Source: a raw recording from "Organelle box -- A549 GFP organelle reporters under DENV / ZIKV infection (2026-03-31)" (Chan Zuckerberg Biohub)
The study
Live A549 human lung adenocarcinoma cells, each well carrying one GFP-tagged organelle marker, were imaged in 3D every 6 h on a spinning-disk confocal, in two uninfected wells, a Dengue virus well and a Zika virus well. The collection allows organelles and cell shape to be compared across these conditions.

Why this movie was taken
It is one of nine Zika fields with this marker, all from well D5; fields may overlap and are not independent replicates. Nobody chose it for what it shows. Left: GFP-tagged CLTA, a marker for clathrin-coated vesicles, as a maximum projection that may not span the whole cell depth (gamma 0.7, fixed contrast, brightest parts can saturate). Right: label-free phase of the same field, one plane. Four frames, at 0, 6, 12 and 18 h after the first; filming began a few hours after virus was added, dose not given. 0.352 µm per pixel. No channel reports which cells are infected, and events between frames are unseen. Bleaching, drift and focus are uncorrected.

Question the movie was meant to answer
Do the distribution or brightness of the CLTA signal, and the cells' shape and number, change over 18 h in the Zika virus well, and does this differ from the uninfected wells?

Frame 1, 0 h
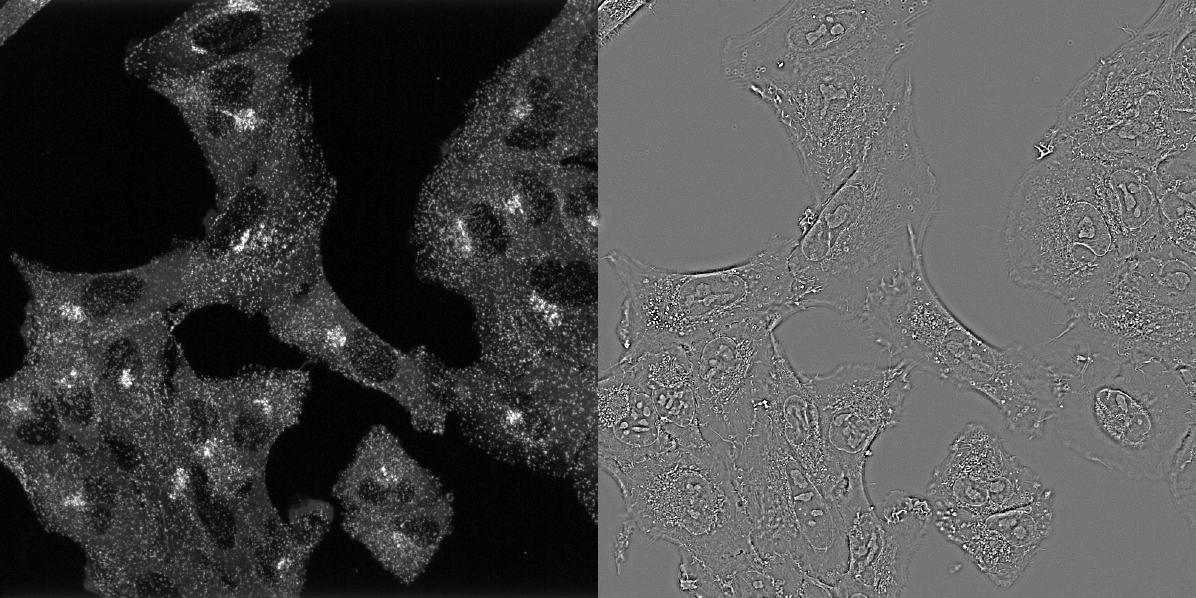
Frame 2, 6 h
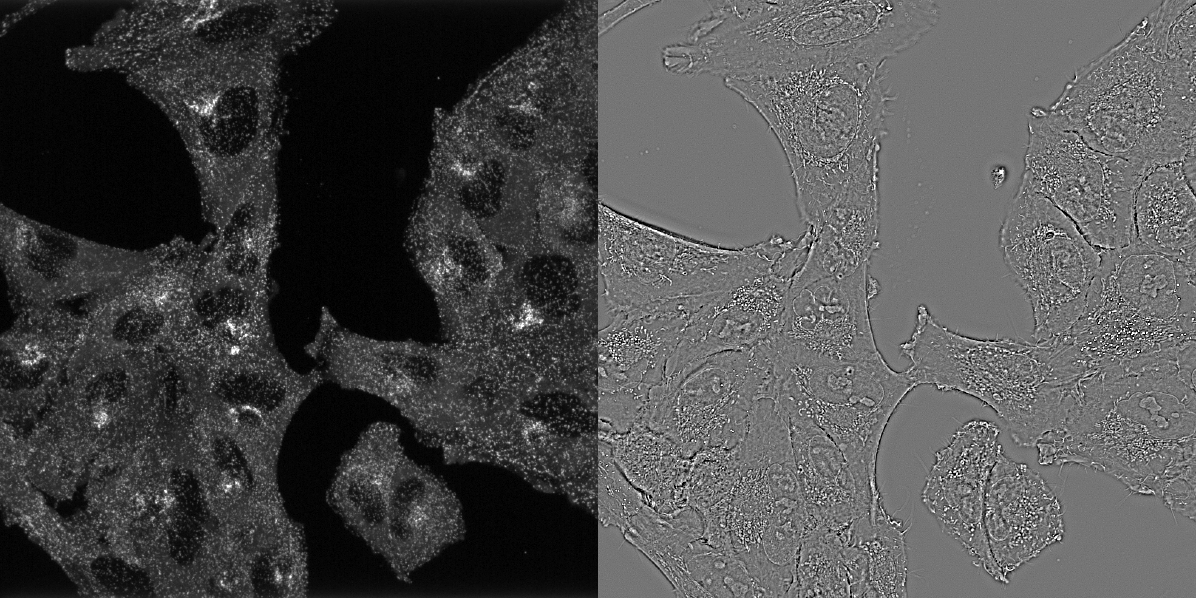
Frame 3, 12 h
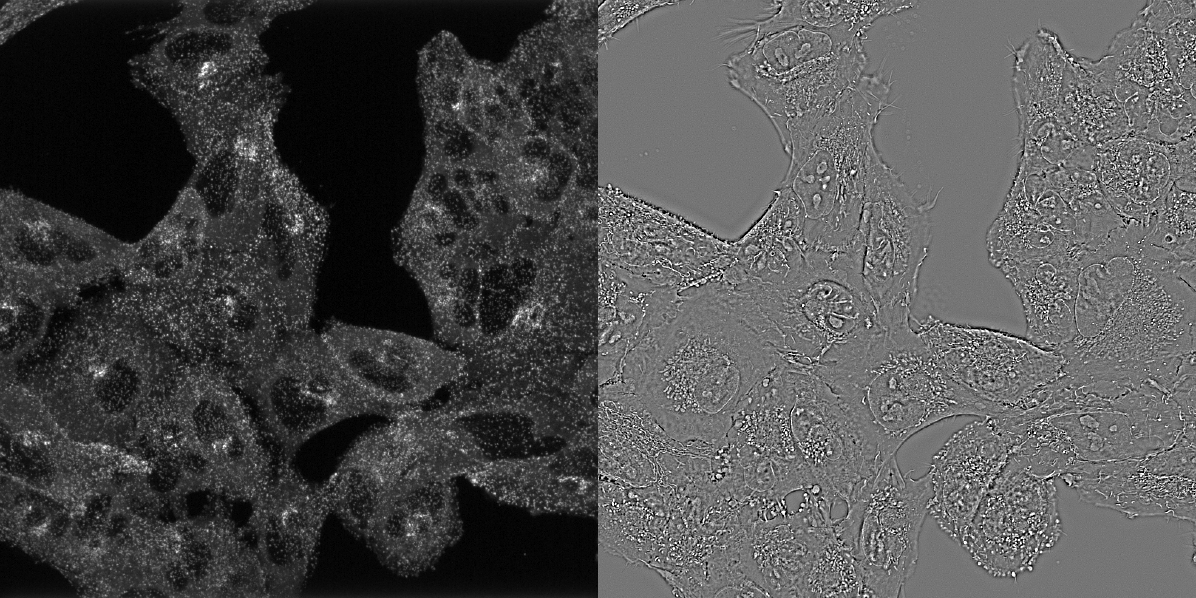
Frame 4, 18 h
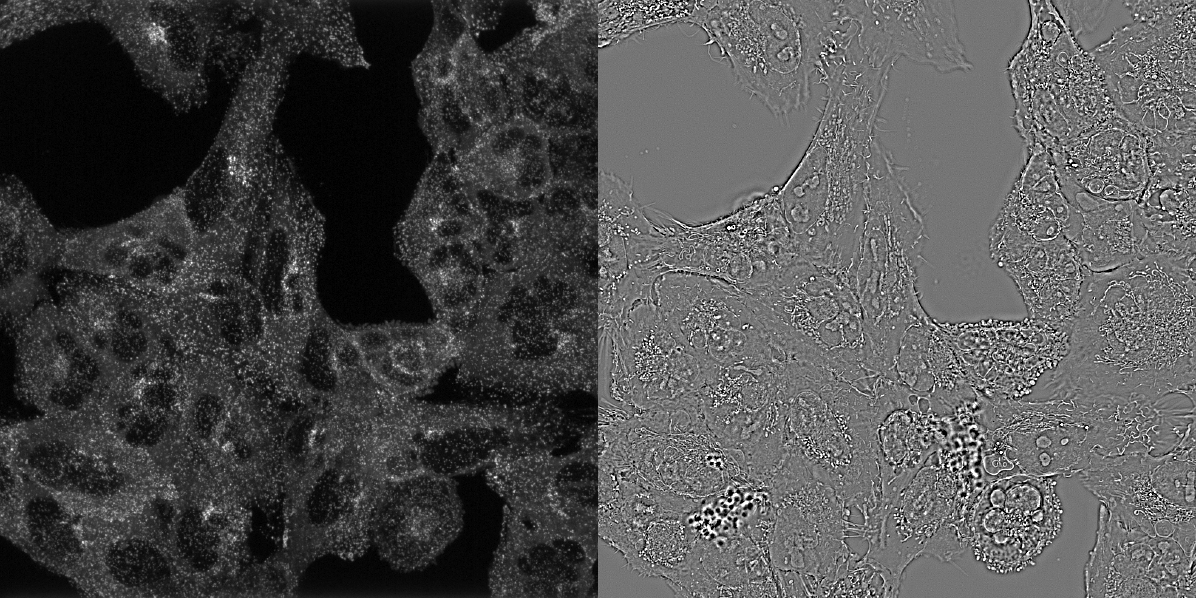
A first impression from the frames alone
Juxtanuclear clathrin clusters are lost while peripheral CLTA puncta persist. Seen: most cells have a compact bright CLTA cluster beside the nucleus at 0 h. By 18 h few strong clusters remain, yet puncta still fill the cytoplasm. The notes count about 25, 16, 13 and 7 strong clusters, with only small falls in haze and puncta density, while four uninfected fields end with as many or more than they began. Known: clathrin at the trans-Golgi and endosomes uses different adaptors from clathrin at the plasma membrane. Inference: the Golgi/endosome pool is selectively dispersed or stops recruiting coat, while coat assembly at the surface continues. Focus, projection depth and a single Zika well limit this.

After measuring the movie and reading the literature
Bright clathrin patches fade in virus wells
In one Zika field and one Dengue field of human lung cells, most of the bright clathrin patches beside nuclei became faint or loose over 18 hours while scattered clathrin dots remained; two more Zika fields changed less, and two uninfected fields lost few or none.

What cannot be tested comes first: no channel marks infected cells, the Golgi, AP-1 or AP-2, and each virus has one well. The cause and the identity of the patches are therefore inference. The archive projection may not span the cell, so a change in patch height could contribute and only full stacks could exclude it.

Clathrin shows two arrangements here: scattered puncta, and a compact bright patch beside the nucleus, where trans-Golgi and recycling-endosome coats normally lie (established knowledge). In the main Zika field the bright patches weaken. Scored against puncta in the same frame, strong ones fall 19, 12, 8, 6 over 18 h, and the strongest class 13, 6, 4, 1. A separate contrast measure gives 19, 12, 6, 5. The core of the 20 brightest falls from 4.8 to 3.3 times haze. Faint patches remain and increase, as they do in controls, so the word is weakened rather than lost. By eye they look loose or granular.

Puncta do persist. Their haze-scaled density ends at 0.89 of its start, inside the 0.81-0.91 of the two uninfected fields, and their brightness falls equally. Dimming and blur tests do not reproduce the main loss, and saturation works the other way.

Repetition is uneven. One Dengue field is as clear as the main one, 16 to 5. Two further Zika fields fall only at high thresholds, 10 to 7 and 12 to 9, with no count loss at a lower threshold (17 to 18 in both), and the core in ZIKV_1 barely moves. Uninfected fields hold, 27 to 27 and 19 to 21, but a very bright cell adds false hits in the first, and their density per area falls to 0.69 and 0.76 as cells spread. A cruder per-nucleus score also falls in uninfected cells, 0.75 to 0.39, against 0.65 to 0.26 in Zika. The virus-well effect is probable, strong in two of four infected fields counted.

The likeliest cause is loosening of the Golgi region with its clathrin. DENV and ZIKV turn GM130 diffuse at 48 h in other cells (PMC8648732). What is new is the clathrin view in live A549 cells within the filmed 18 h, with puncta as an internal comparison. Selective failure of clathrin recruitment, or general stress in cells that are visibly granular by 18 h, remain open. The same score with Golgi, AP-1, AP-2 and viral antigen staining would decide.

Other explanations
1. Selective loss of clathrin recruitment on an intact Golgi - about 15%. For: integrated excess falls by 35% in the main field, so it is not only spreading, while puncta behave as in controls. Against: patches often look spread rather than gone; excess also fell 21% in un2_4. Untested: no Golgi or adaptor marker.
2. General stress or early death in virus wells, with rounding and overlap - about 15%. For: granular or vacuolated cells at 18 h. Against: many flat cells have weak patches; no consistent link to phase roughness.
3. Crowding or culture time as the whole cause - about 5%. For: the per-nucleus score and strong-patch density fall in uninfected fields too. Against: un2_4 reaches a larger cell area than the main field and ends with 21 strong patches against 6.
4. Well difference, or projection depth missing the patches - about 10%. For: one well per virus; the archive projection may not span the cell. Against: same direction in two virus wells; puncta change as in controls.
5. Bleaching, blur or saturation - very unlikely, though strong defocus lowers the highest patch class (15 to 8 at 3 px blur).

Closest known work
Nearest: PMC8648732 (opened, passages): DENV and ZIKV in Vero, BHK-21 and C6/36 cells at 48 h turn juxtanuclear GM130 diffuse, like monensin; DENV NS1 alone does it in Vero-E6 and BHK-21. Same: both viruses, loss of a compact juxtanuclear pattern. Differs: cis-Golgi marker, fixed cells, not A549, no clathrin. Left as new: live GFP-CLTA in A549, with patches weakening within the 18 h filmed while puncta stay.
PMC8435300 (opened, passages): Golgi barely visible by electron tomography in ZIKV-infected glioblastoma cells; no clathrin.
PMC4474434 (opened, passages): blocking AP-1 traffic or AP-1A lowers DENV replication, inhibitor also tested in A549; passages read do not report clathrin redistribution.
PMC7925091 (abstract only): HCV fragments the Golgi.
PMC8778788 (abstract only): influenza A disperses the trans-Golgi network.
PMC8156722 (abstract only): review of viral interference with adaptor complexes.

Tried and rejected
- Fixed-intensity count (>0.10): 23, 24, 26, 18, so no fall until 18 h; too permissive, but it counts against a simple disappearance.
- Low relative threshold: main field rises 35 to 71, probably from nucleus/cytoplasm contrast.
- Fixed-threshold puncta density suggested a larger puncta fall in the main field; the haze-scaled test does not support it.
- Dark-hole nucleus segmentation: unreliable; reported because it weakens the contrast.
- Phase roughness as an infection proxy: inconsistent.
- other7/other8 could not be viewed.
- Not opened: ZIKV_7, DENV_4. No blinded scoring; cells not tracked across 6 h gaps. No raw stacks available.

